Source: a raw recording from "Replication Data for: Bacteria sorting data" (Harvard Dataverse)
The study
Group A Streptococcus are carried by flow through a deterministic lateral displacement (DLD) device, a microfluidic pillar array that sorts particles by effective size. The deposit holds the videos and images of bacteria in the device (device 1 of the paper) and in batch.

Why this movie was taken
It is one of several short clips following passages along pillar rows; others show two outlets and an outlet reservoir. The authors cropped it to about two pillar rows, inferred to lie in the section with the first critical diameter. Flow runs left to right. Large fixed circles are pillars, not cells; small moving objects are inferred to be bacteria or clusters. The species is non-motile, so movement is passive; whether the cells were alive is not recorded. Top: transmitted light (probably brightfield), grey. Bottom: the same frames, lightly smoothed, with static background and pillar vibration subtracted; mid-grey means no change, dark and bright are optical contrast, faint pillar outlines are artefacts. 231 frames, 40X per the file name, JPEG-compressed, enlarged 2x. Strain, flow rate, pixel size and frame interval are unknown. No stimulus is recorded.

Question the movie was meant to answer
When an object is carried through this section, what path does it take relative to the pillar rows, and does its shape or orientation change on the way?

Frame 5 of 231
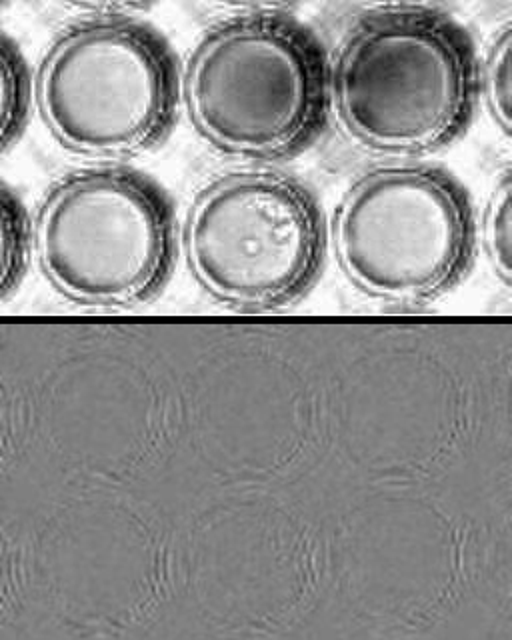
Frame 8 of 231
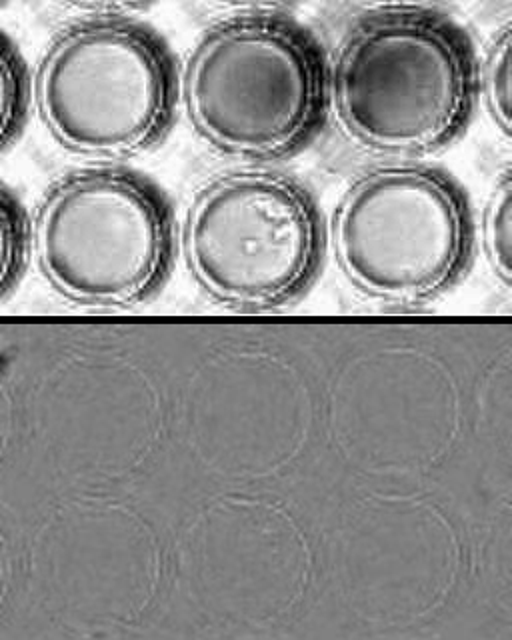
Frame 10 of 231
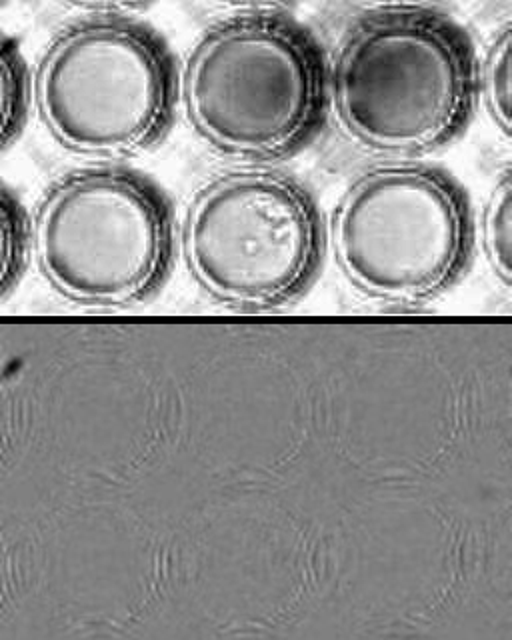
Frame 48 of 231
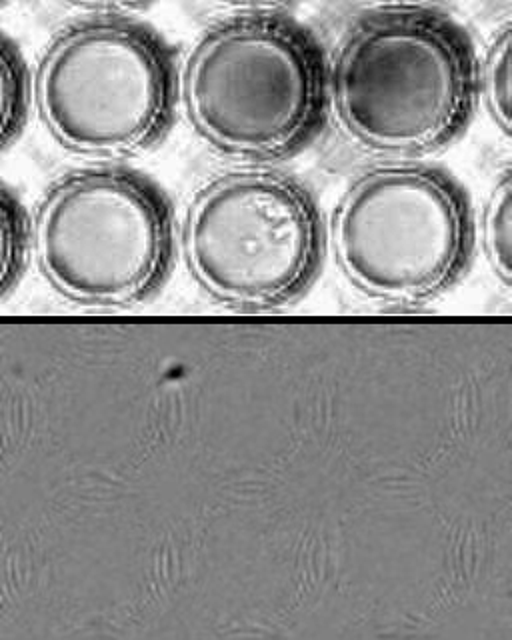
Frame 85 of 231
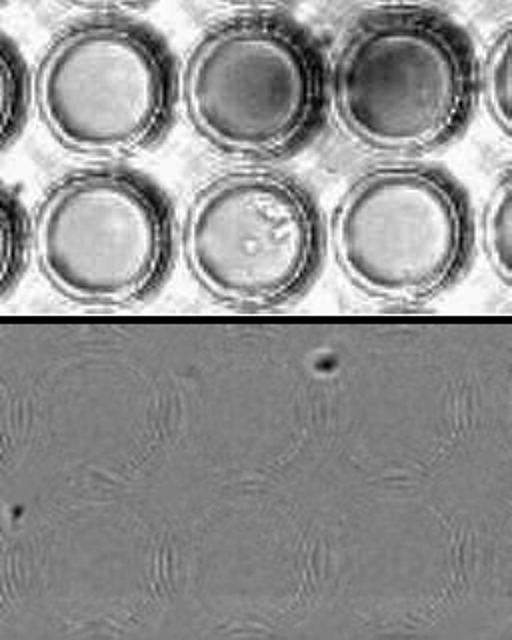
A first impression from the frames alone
Tumbling looks phase-locked to the array: about half a turn per pillar, at the same place each time. Seen: the dark object is oblique, with its leading end raised, in the slow gap. It lies near the flow direction as it climbs, turns steep or upright at or just past the crest, then tilts back before the next gap. The sequence repeats at three pillars, even though the third is crossed in about 20 frames instead of 34-36. Known: shear turns elongated particles, and orientation changes effective size in DLD. Inference: turning follows distance travelled along the array more than elapsed time. A chain would then show each pillar much the same posture, giving it a reproducible effective size rather than a tumbling average.

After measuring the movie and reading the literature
Bacterial clumps roll past pillars, without shared rhythm
One small bacterial clump lay at a similar tilt in three of four successive gaps and may turn about half a revolution at each pillar between them, but three other clumps did not show a half-turn per pillar, so the array does not seem to impose one posture.

The tests that would settle this claim could not be run: no flow simulation, no chains of known length, no longer track. The one available comparison, other clumps in the same array, went mostly against it.

A clump carried past a pillar sits in sheared fluid and should turn. The first reader proposed more: half a turn per pillar, locked to the array, so that each pillar meets the same posture.

The description partly holds for the upper-lane clump. It crosses three pillar spacings in 34, 35 and 19 frames. Its axis turns from 43 to -2 degrees at pillar 1 and 24 to -18 at pillar 2; at pillar 3 it barely changes until late. A steep image appears near all three crests, but there contrast falls to a third or less, fringes streak the image and the third crest lies near the crop edge. The half-turn itself is never followed. Gap angles are 27, 13, 16 and 58 degrees: three of four alike. Collapse on position is suggestive, p 0.025 to 0.075 over 24 analysis settings, and 0.017 to 0.027 without the fourth gap.

A fixed rod drawn into empty frames does not appear to turn, so subtraction does not create the effect in the gaps; lensing at crests remains possible.

Two further clips share the main movie's pillars (background correlation 0.998). An elongated clump there turns 117, 46 and 72 degrees per spacing, with gap angles 19, 81, 35 and -37. A two-lobed cluster has gap angles -62, 52, -61 and 34. A compound object in a third clip shows no half-turn. So none of the three shows a half-turn per pillar. Against my reading, the elongated clump does depend on position better than chance when low-contrast frames are kept (p 0.013 to 0.062), though not in high-contrast frames (0.07 to 0.34); the cluster never does (0.53 to 0.95). A weak position preference, or pillar optics, could give that.

Net turning is clockwise in four of four measured objects, though single steps reverse. Shear rotation with object-specific phase is the best account, but the cause is inferred. I had suspected that the upper clump turns more because it rides nearer its pillars; across nine passages nearness and turn correlate (rho -0.72), but only because that clump differs from the rest (rho -0.03 without it).

The source paper could not be found. The nearest paper opened, on red cells, already describes tumbling with changing effective size and mismatch with the array period; DNA rotation in such arrays is also reported. Left over are four objects' angle traces, and a weak question about clumps nearest the pillars.

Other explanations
1) Real locking or near-locking of P. For: collapse p 0.017-0.075 across settings, 3 of 4 gaps alike. Against: fourth gap, flat pillar-3 climb, C's absence of locking and A's drifting gap angles. About 10%. 
2) Pillar optics give a position-dependent apparent angle. For: contrast loss and fringes at crests; A's collapse appears only when low-contrast frames are admitted; compact Q also reads steep past crests. Against as a full account: at x about 134 A reads -18 deg and C -84 deg; fixed rods do not turn, although injection cannot imitate lensing. About 15% as the main cause of P's sequence. 
3) Weak posture preference without locking: elongated bodies in shear linger near the flow direction (established knowledge). A's crest angles are -1, 24 and 13 deg, but C's and P's are not alike. Compatible with the best explanation. 
4) Shape or focus change of a compact cluster. For: C and the third clip's object change appearance, P's aspect ratio falls late. Against: P is clearly elongated in the first two gaps. About 5%. 
5) Turning set by elapsed time: not tested. Slow viscous flow predicts turning per distance at any speed (established knowledge), so distance dependence would not itself show locking.

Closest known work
Nearest opened: PMC5052630 (passages): red cells in DLD arrays; tumbling gives a constantly changing effective radius, and a mismatch between cell motion and periodic geometry can leave different orientations after a lane swap. Same: rotation interacting with array period. Differs: deformable red cells, no bacteria, no angle-versus-position plot seen in the passages. 
PMC9611613 (opened, passages): long DNA in DLD; visible rotation, said to favour displacement, citing reports on cell clusters (Zeming 2013), bacteria (Beech 2018, by chain length) and parasites (Holm 2011), which I did not open. 
PMC13118485 (opened, passages): clusters and microspheres; shape and size variation spreads trajectories near the critical diameter; routing, not orientation. 
PMC6630740 (opened, passages): simulated red cells and non-circular particles; no phase locking in the passages. 
Left as new: only per-object angle traces against pillar position for four streptococcal objects, which show no common half-turn.

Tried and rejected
A local-maximum tracker lost P after f94 at the crop edge; a dynamic-programming tracker also ran to the edge, so crest 3 was re-measured with a guided path. Summed unwrapped angles were rejected where steps exceed 45 deg (P 3 steps, Q 6, C 2, A 0). Q was used only as a compact control: 8 usable steps. The third clip's object is compound and its outline fragments; its angle stays within about -30 to +17 deg and was not put through the collapse test. My earlier wording that turning is almost always clockwise was too strong and is replaced by counts. The nearness explanation was tested and is weak. EXCERPTING AND PROCESSING: crop hides part of crest 3; background subtraction, smoothing and JPEG compression could alter crest images, not the gap angles (fixed rods stay put). No repeated frames (minimum frame difference 4.5, median 5.2); skipped frames and the frame interval cannot be checked. Angles are projections, so out-of-plane turning is untested. Not run: simulation of rigid and flexible rods, chains of known length, more pillars.

